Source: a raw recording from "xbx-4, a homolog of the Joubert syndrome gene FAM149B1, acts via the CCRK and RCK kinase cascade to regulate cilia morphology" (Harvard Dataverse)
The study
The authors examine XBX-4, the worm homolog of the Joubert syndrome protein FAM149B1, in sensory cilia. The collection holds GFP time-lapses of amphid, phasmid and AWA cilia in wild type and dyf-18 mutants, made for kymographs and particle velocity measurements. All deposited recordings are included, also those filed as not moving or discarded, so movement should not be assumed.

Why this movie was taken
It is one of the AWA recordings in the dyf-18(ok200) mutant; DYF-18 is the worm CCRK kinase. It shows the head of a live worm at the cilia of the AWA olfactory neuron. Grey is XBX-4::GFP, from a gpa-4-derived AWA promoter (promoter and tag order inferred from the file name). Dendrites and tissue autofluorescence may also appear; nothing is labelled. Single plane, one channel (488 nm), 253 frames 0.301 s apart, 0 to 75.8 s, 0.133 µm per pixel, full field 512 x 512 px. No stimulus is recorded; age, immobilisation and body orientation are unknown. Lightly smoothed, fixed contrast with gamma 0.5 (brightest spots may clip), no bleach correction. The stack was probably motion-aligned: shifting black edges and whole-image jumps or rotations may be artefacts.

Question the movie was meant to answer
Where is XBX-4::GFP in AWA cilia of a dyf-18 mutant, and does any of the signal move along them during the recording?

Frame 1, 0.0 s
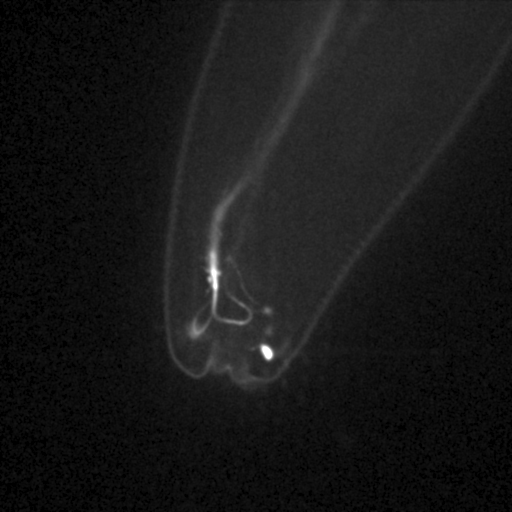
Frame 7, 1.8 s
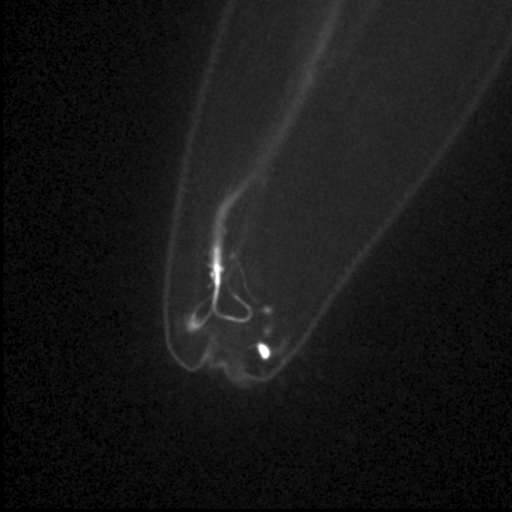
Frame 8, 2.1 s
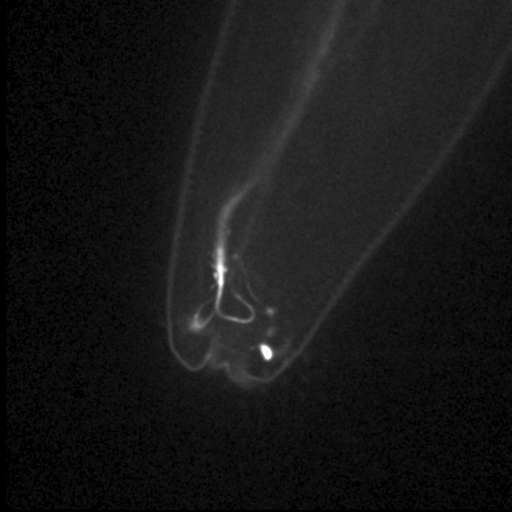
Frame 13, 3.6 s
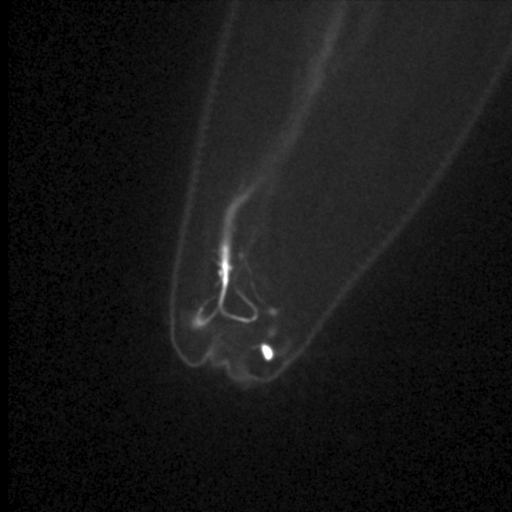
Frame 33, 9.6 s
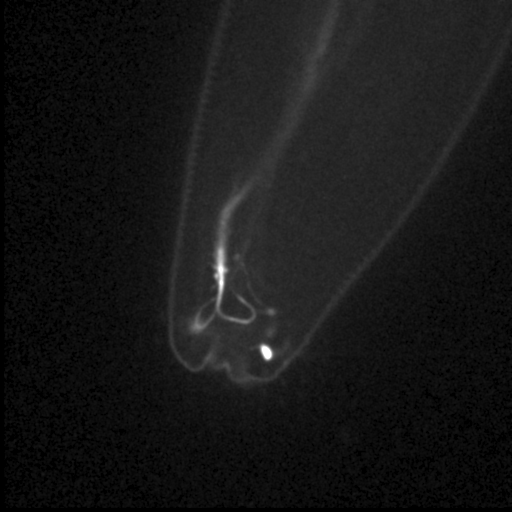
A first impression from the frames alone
XBX-4 peaks speed up as they move outward, from about 0.1-0.2 µm/s on the shaft to 0.5-0.6 µm/s on the distal limb. Seen: successive peaks creep along the shaft, cross the first limb at 0.2-0.4 µm/s and mostly run faster up the returning limb. One path can be followed from about 10 s to 62 s, and a later peak repeats the pattern from 61 to 73 s. Known: in other worm chemosensory cilia kinesin-II crosses the transition zone slowly before IFT speeds up. Inference: the slow zone here includes the visible shaft, which could mean a long crowded proximal region, a late hand-over between motors, or an effect of losing DYF-18. Foreshortening of a shaft tilted in depth could exaggerate the difference, and there is no matched wild type.

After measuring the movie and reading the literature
Ciliary cargo speeds up after leaving the shaft
In one mutant worm, glowing XBX-4 protein creeps at about 0.14 µm per second along the first 3 µm of a smell-sensing cilium and moves roughly twice as fast farther out, but it does not keep speeding up, and the one other mutant animal that could be measured shows no matching slow stretch.

The limits come first. The pattern appears in 1 of the 2 movies that could be measured, out of 6 examined. No wild type could be measured, there is no z-stack, and no motor or transition-zone marker is present. The cause is therefore untested.

The AWA neuron senses odours with a cilium that normally branches like a tree. In this animal, lacking the kinase DYF-18, it is a simple loop: a shaft, a bend, a first limb, a turn and a returning limb. XBX-4::GFP marks it and visibly moves.

After registering and re-tracing the cilium, the kymograph shows outward tracks that are slow on the shaft and faster beyond it. From about 1 to 3 µm beyond the compact basal peak, peaks move at 0.10-0.16 µm/s in both halves of the movie. In the first half they move at 0.30-0.38 µm/s at 7-12 µm; in the second half distal estimates are scattered (0.16-0.46) and tight only at 12 µm, 0.36. Shuffling abolishes the correlation, and a fixed path agrees at short lags. Two tracks span shaft and first limb, and both speed up (0.14 to 0.37; 0.21 to 0.32).

The stronger claim, that speed keeps rising to 0.5-0.6 on the returning limb, fails as a rule: only 2 of 5 tracks there reach 0.5. The first reader's long path accelerates once and then drops to 0.21, and the brightest track runs at 0.28. The better description is one step, then variable speed, with the step unresolved just beyond the bend.

Could projection do this? Tilt alone would need the shaft to dive about 7 µm through focus, yet it is as sharp as the limbs. With one plane and unknown optics, a partial contribution remains possible.

The ordinary explanation is slow entry. In other worm chemosensory cilia kinesin-II speeds rise from about 100 to 350 nm/s across the transition zone and increase further after about 1 µm, as OSM-3 takes over (PMC11043347). Wild-type AWA has one transition zone and a 1.2 µm middle segment (PMC3965213). Applying that here is inference. A zone of 3 µm or more could reflect loss of DYF-18, but in dyf-18_009 peaks travel at a uniform 0.34-0.40 µm/s from its compact peak onward.

The source paper could not be opened; its record says AWA velocities were quantified. A later paper measured AWA transport only in the proximal stalk. What is left as new is one example, in one dyf-18 animal with XBX-4, of a known behaviour.

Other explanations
1) Foreshortening of a tilted shaft as the main cause: about 20%. A change from 0.14 to 0.33 needs about 65 degrees of tilt, so about 7 µm of depth over 3.5 µm of projected shaft. Against: apparent width is 0.50-0.60 µm all along the shaft, as narrow as the limbs. For: single-plane data, unknown optics, and a step lying near the bend, where geometry changes. A z-stack is needed and does not exist here. A partial contribution cannot be excluded.
2) A dyf-18-specific lengthened slow zone or delayed motor hand-over: about 10%. It would explain more than 1 µm. Against: not seen in dyf-18_009; no wild type.
3) Different peaks joined by mistake: about 5% for the slow/fast contrast, which the track-free correlation also shows in the early half; higher for the identity of track A after 44 s.
4) Drift, bleaching, focus or processing artefact: about 5%. Common-mode removal, shuffling and a fixed path agree; no duplicated frames.
5) Train brightness or choice of microtubule branch: about 5% as the whole cause; may explain the 0.2-0.5 distal spread (bright C and late A are slow). Not tested quantitatively.

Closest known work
Nearest opened: PMC11043347. Same: slow entry (about 100 to 350 nm/s across the transition zone), then acceleration and kinesin-II to OSM-3 handover. Differs: single-molecule imaging of motors, dynein and tubulin, other chemosensory cilia, slow zone about 1 µm. Left as new: the same kind of step with XBX-4 in an AWA cilium of one dyf-18 animal, over a zone of 3 µm or more.
PMC11593760 (opened): OSM-6 IFT in AWA, proximal stalk only; speeds are in its S2 Table, not readable here.
PMC3965213 (opened): wild-type AWA ultrastructure, single transition zone, 1.2 µm middle segment, then disordered branches; no transport in the passages read.
PMC9391949 (opened): AWA lacks clearly demarcated middle and distal segments; DYF-18 upstream of DYF-5; no speeds in the passages read.
PMC7018031 (search result only): crowding of kinesin-II in vitro.
PMC3555962 (search result only): abstract states that both kinesins carry particles in the middle segment and OSM-3 alone moves faster in the distal segment of amphid channel cilia.
PMC13126320 (opened): xbx-4 behaviour; no transport in the passages read. PMC12020746 (regional motility of OSM-3; title seen) was not in the open collection.

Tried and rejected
Frame shuffling as a null: correlation collapses. Fixed path, two widths, three lags: same contrast at 1.5 and 2.4 s; at 3.3 s some positions fail (best values -0.58 to -1.48, r about 0.2). Lag 4.2 s: most bend and outer positions fail. Width along the path as a tilt test: uniform on the shaft; up to 0.71 µm at the turn late in the movie, so the turn is slightly out of focus then. Mean intensity along the path as a flux test: falls between 1 and 4 µm, the reverse of a simple speed-independent profile is not interpretable because of bleaching, blur and focus. Retrograde speed by region as a tilt control: correlations near zero in most regions, no usable estimate, although faint inward tracks are visible near 26-31 s and 38-42 s. Track I rejected. dyf-18_003 and 037 untestable; wt_060 and wt_072 gave no measurable tracks.
Data handling: display gamma was inverted from the stated value; clipping affects bright basal pixels and the stationary bright body; the main movie is not frame-averaged; the authors' alignment was replaced by local registration. None of these readily slows the shaft alone, but projection of a tilted shaft into one plane could produce part of the contrast.

